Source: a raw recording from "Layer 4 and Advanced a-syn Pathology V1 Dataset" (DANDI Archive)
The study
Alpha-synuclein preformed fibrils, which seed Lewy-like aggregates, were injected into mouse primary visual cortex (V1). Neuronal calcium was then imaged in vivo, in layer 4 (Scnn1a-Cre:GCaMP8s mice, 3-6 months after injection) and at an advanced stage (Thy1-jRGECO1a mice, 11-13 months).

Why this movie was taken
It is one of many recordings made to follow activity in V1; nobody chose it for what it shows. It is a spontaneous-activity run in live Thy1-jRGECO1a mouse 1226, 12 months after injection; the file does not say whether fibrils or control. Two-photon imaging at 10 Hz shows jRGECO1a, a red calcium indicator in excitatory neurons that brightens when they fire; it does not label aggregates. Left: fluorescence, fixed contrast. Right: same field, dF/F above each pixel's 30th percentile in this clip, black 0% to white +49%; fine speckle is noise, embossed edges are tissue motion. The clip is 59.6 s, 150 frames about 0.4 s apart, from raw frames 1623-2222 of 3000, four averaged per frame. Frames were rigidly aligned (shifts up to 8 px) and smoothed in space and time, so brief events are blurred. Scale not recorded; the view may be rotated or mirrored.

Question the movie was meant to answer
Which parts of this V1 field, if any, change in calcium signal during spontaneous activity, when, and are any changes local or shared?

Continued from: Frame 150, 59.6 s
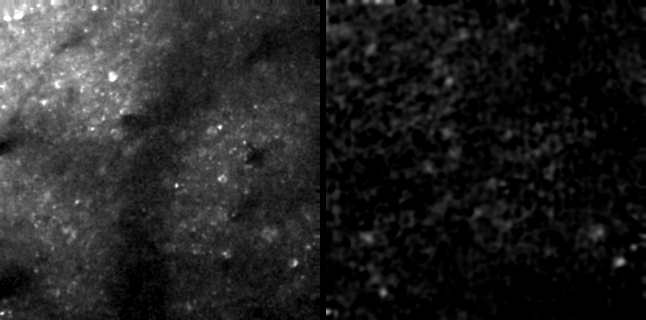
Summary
Excitatory neurons in this V1 patch generate calcium transients in single cells and in shared episodes, probably through spiking under recurrent input and changing brain state. Transients last from under a second to several seconds; jRGECO1a in Thy1 neurons halves within 0.2 s (PMC6181368), so the long ones imply continued firing. Shared neuropil rises of about 3-11% peak near 2.8, 5.2, 9.2, 14.4, 22.4, 35.2, 38.0, 42.8, 50.4, 54.8 and 58.0 s, separated by lulls such as 6.4, 16.0 and 34.0 s. The one near 42.8 s is prolonged, ending only by 47.6 s. Each recruits only some somata, and their peaks are staggered. Single neurons also fire in quiet neuropil: at 11.2 s three separated somata are bright in a nearly silent field. The ring-shaped neuron between band and pit bursts repeatedly, including 18.4-20.8, 34.4-36.8 and 40.8-42.0 s. A band-side neuron stays very bright from 43.6 to 47.6 s, and a low-corner cluster fires around 56 s. Steady puncta keep their contrast until 41.2 s, then lose up to 40% of it in two spells, 41.6-47.2 and 53.6-58.4 s, when the tissue moved.

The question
The movie answers this largely. Calcium clearly changes in scattered somata on both sides of the dark band and, more weakly, in neuropil across most of the field. Local changes are the most secure: compact, bright somata at 0.0, 11.2, 34.4 and 48.8 s stand against quiet surroundings. Shared changes are clearest at 2.4-2.8, 9.2, 14.0-14.4 and 22.0-22.4 s, when haze and several somata rise together in a sharp image; neuropil in different regions rises and falls together (correlations 0.6-0.95), with the low corner the most independent. A steadier recording of the same mouse also shows shared rises without loss of sharpness, as other V1 work finds for neuropil (PMC5519560). The rises at 42-47, 54.8 and 58.0 s are less certain in size, because blurring alters apparent dF/F. Causes, spike order and any effect of alpha-synuclein cannot be determined: behaviour, treatment and aggregates are not shown.

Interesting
First, the ring-shaped neuron fires at least a dozen times, sometimes 1-2 s before a shared rise (34.8 and 41.2 s), yet falls silent in those at 2.4 and 14.4 s. Its trace leads neuropil with a correlation of only 0.34, about the limit expected by chance. It may be intrinsically bursty or receive private input. Repeated bursting is fairly certain, a leading role is not. Event-triggered averages over the full session, then single-cell optogenetic stimulation, would test it.

Second, neighbouring neurons fire in staggered groups, beside the band at 9.2-11.6 s and in the low corner at 55.2-58.0 s. Local coupling or common input could explain this. Confidence is low to moderate, since sequences are few. Faster imaging over the full session could test whether the order recurs beyond chance.

Third, image blur begins about 0.4-0.8 s before the haze at 42.0 and 54.4 s. Body movement often displaces the imaging plane in behaving mice (PMC7318612), so these episodes may mark bouts of movement or arousal, although blur could also inflate the haze. Confidence is low to moderate. Pupil and locomotion records, an activity-independent reference fluorophore and multi-plane imaging would separate these.

